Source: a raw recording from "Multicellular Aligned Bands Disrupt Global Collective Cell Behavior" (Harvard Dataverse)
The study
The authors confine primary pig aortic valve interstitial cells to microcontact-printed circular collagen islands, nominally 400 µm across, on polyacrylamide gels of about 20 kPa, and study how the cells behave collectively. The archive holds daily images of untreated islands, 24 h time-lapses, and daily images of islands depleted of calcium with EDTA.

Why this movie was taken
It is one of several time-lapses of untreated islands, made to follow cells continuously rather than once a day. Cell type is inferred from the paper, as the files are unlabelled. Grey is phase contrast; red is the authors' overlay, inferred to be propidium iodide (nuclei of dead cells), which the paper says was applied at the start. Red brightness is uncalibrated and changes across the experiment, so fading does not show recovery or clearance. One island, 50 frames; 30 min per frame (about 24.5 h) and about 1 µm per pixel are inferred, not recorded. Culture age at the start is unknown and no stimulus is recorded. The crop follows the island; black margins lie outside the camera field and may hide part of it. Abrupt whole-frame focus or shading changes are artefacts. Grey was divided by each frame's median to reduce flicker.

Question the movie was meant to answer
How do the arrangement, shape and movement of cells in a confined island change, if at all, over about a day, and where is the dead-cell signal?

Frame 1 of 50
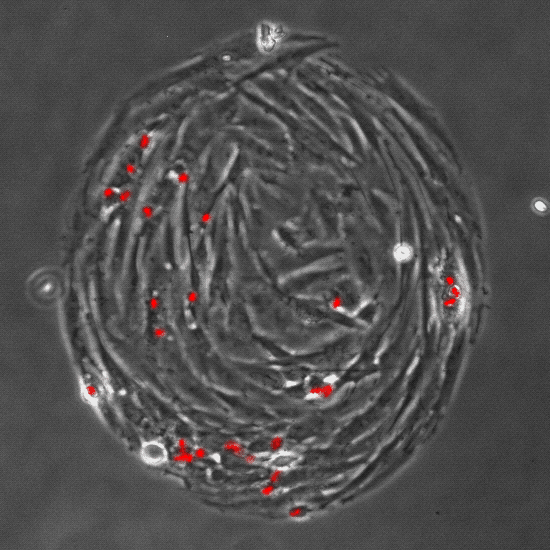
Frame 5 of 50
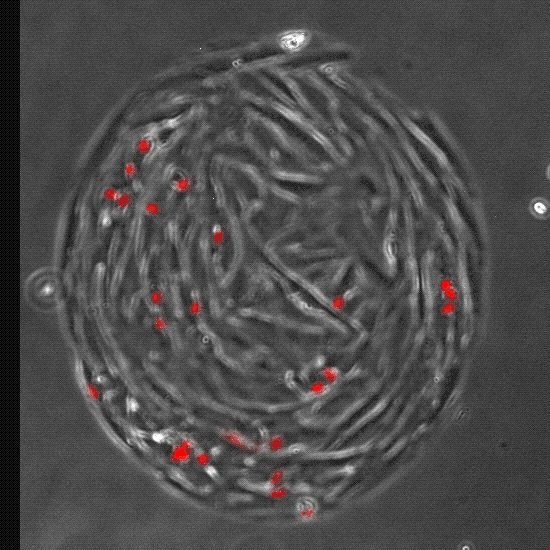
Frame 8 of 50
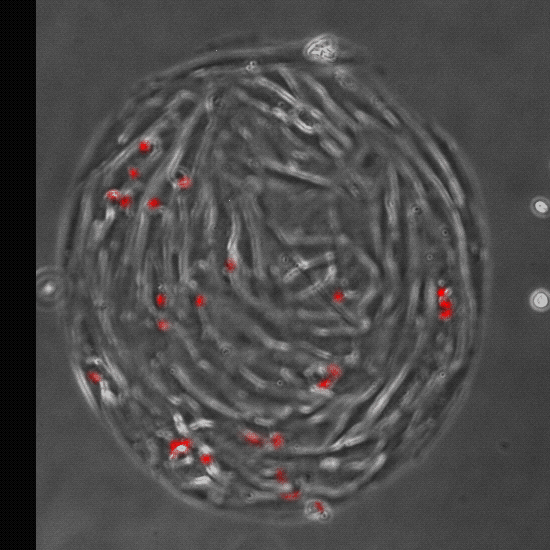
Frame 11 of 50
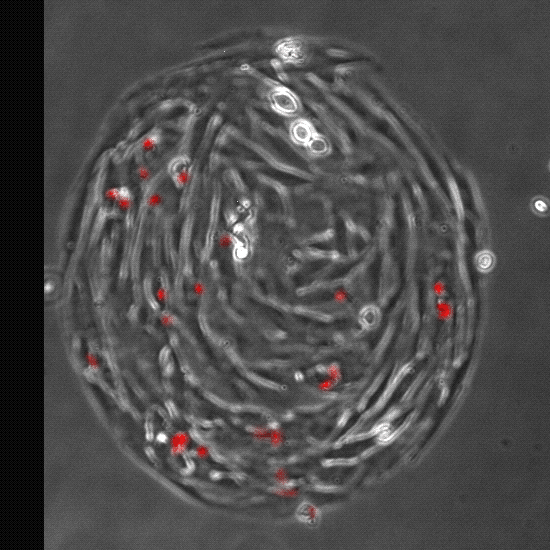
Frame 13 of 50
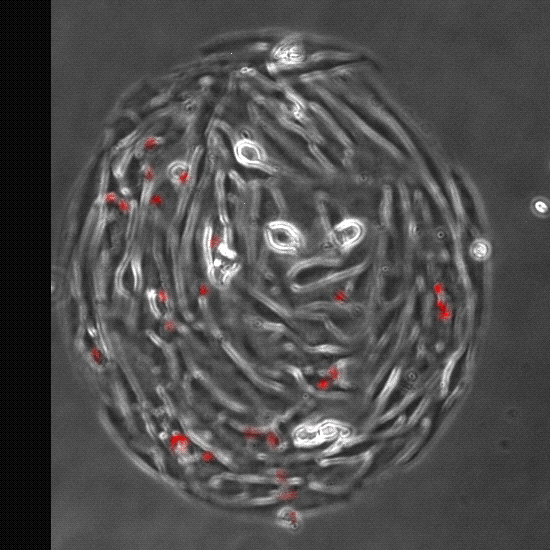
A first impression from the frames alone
Loss of concentric order may be two half-strength defects separating, not disordering. The belt halfway in loses concentric order while its cells stay locally parallel. The frames show two places where orientation turns sharply. One is the fan apex below the upper-left rim, where the left stream and the upper diagonals meet (clear in 15-18 and 37). The other is the lower side of the core, where steep streams end on the lower arcs. By 44-50 steep spindles run through most of the upper interior, almost to the top rim. Known nematic physics says edge-aligned cells in a disc need total charge +1, commonly carried by two +1/2 defects. I infer that one defect stays near the core while the other moves toward the top edge, which would also explain the late loosening there. A uniform spiral tilt could lower the same score, so the score alone cannot decide.

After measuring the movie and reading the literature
Paired swirl defects shift off-centre, not apart
In one round patch of heart-valve cells, two points where the cell pattern turns sharply are there from the first image and end up nearer one edge a day later without moving further apart, so cells between them stop following the rim although they still lie parallel to their neighbours.

Two limits first. Movement of the defects is seen in one island only (0 of 3 others repeat it with falling order), and a random-wander test does not exclude chance motion (p 0.21-0.53).

Spindle-shaped valve cells here align with the island edge, so their orientation field must carry charge +1. The first reader proposed two half-strength defects separating over the day, rather than disorder.

The observation holds. Belt concentric order falls from 0.73 to 0.48 while local coherence stays near 0.37-0.41, across gradient and window scales. Loss is greatest above the core, where cells become near-radial yet more coherent.

The two defects are real: net +1 in 50/50 frames at 14, 20 and 26 px smoothing, and at the coarsest almost exactly two +1/2, one at the upper-left apex and one near the core. Finer smoothing adds noisy pairs. Averaging can split a single +1, but a synthetic one split only 0.15 apart, against 0.8 here. A two-defect model beats one +1, a spiral or rings, and predicts about 70% of the belt's fall when fitted to the field, less with tracked positions. About 15 degrees of handed tilt is unexplained.

'Separating' does not hold as a net change. The defects are 0.8 radius apart in frame 1, and separation changes by +0.011 [-0.026, 0.051]. The upper ends further out (+0.185) and the core further in (-0.121). They moved at different times: core mainly in frames 2-25, upper mainly in 26-50, and the core turns back in the last frames. Separation falls in the first half and rises in the second. Image drift, outline error and blur do not account for the shift, though optics change at frame 25/26.

Island 14-1, the only comparable one, keeps its +1/2 pair near the rim but shows steady order and no sustained drift.

Two +1/2 defects in discs of spindle cells are established (Duclos et al., as described in PMC8767198), at symmetric positions of 0.669 radius. Here the pair is closer and asymmetric, and its model energy rises. Cells near the upper defect flow tailward, as in contractile myoblasts, while the defect shifts head first, so cell flow probably does not carry it; matches are weak. The cause is untested. The source paper could not be opened; its title suggests related band-driven disruption.

Verdict: a real, ordinary nematic explanation for the lost order; defect motion is unreplicated and may be wander.

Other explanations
1. The two halves separate over the day (first reader). For: the upper moves outward, and separation rises within frames 26-50 (rho 0.52). Against: already about 0.8 radius apart in frame 1; net change +0.011 [-0.026, 0.051]. About 0.15.
2. Random wander of two defects, with no drive. For: net displacements lie within the wander null (p 0.21, 0.53, 0.27), the defects move at different times, and the core turns back at the end. Against: nothing decisive in one island. This is the leading reading of the motion and is compatible with the best explanation. About 0.6.
3. Uniform spiral tilt. For: tilt grows to about 15 deg. Against: order falls with mean tilt removed, poor fit, opposite tilts at upper left (-30) and upper right (+30). A contributor; 0.05 as main cause.
4. True local disorder. Against: coherence flat at every scale. About 0.03.
5. Focus, drift or change of imaging epoch. For: optics change at 25/26, and the upper trend is absent before it. Against: strong trend within 26-50; blur matching, drift correction and outline jitter leave the result. About 0.07.
6. Elastic relaxation. Against: model excess energy rises from 0.20 to 0.38, and the core moves against its calculated force; one-constant model assumed. About 0.1.

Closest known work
Nearest opened: PMC8767198 (passages), theory of spindle-cell alignment with two +1/2 defects in a disc. It restates Duclos et al. 2017 (Nat Phys; not opened): spindle cells in a disc carry only two +1/2 defects, with an energy minimum at 5^-1/4 (0.669) of the radius on opposite sides. Same: two +1/2, edge alignment, same formula. Left as new: only that valve cells do it, as an asymmetric pair (0.80 and 0.24 late; separation about 0.84 against 1.34) further from that minimum late than early, in one island.
PMC10019763 (passages opened): in contractile myoblast sheets, flow at +1/2 cores is tailward and most defects move tail first; a subset is stationary. Here flow near the upper defect is also tailward, but the defect shifts head first.
PMC8478414 (passages opened): fibroblasts on discs turn radial at the boundary by 48 h in compact cells. Here the inner belt turns radial, cells stay spindle-like and most of the rim stays circumferential.
PMC10334361: source, could not be opened.

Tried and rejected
Automatic island mask failed (filled the frame); replaced by a hand-fitted ellipse with jitter. Smoothing of 10 px gave noisy extra pairs and was not used for tracking. One +1 and uniform spiral fitted worse. A steady, rigid drift of the pair, which I first favoured, is withdrawn: the defects move at different times and wander is not excluded. Cell flow by block matching recovers a planted shift exactly (n 11), but real peak correlation is only 0.44-0.55. Near the upper defect flow is downward (tailward), 2.2 +/- 0.7 px/frame in frames 2-24 (23/23 matches) and 3.0 +/- 0.7 in 26-49 (19/24). Near the core it is near zero early (19/23) and upward 2.2 +/- 0.7 late (18/24). Suggestive only: some matches may be wrong. Islands 1-2 and 3-2 unsuitable.

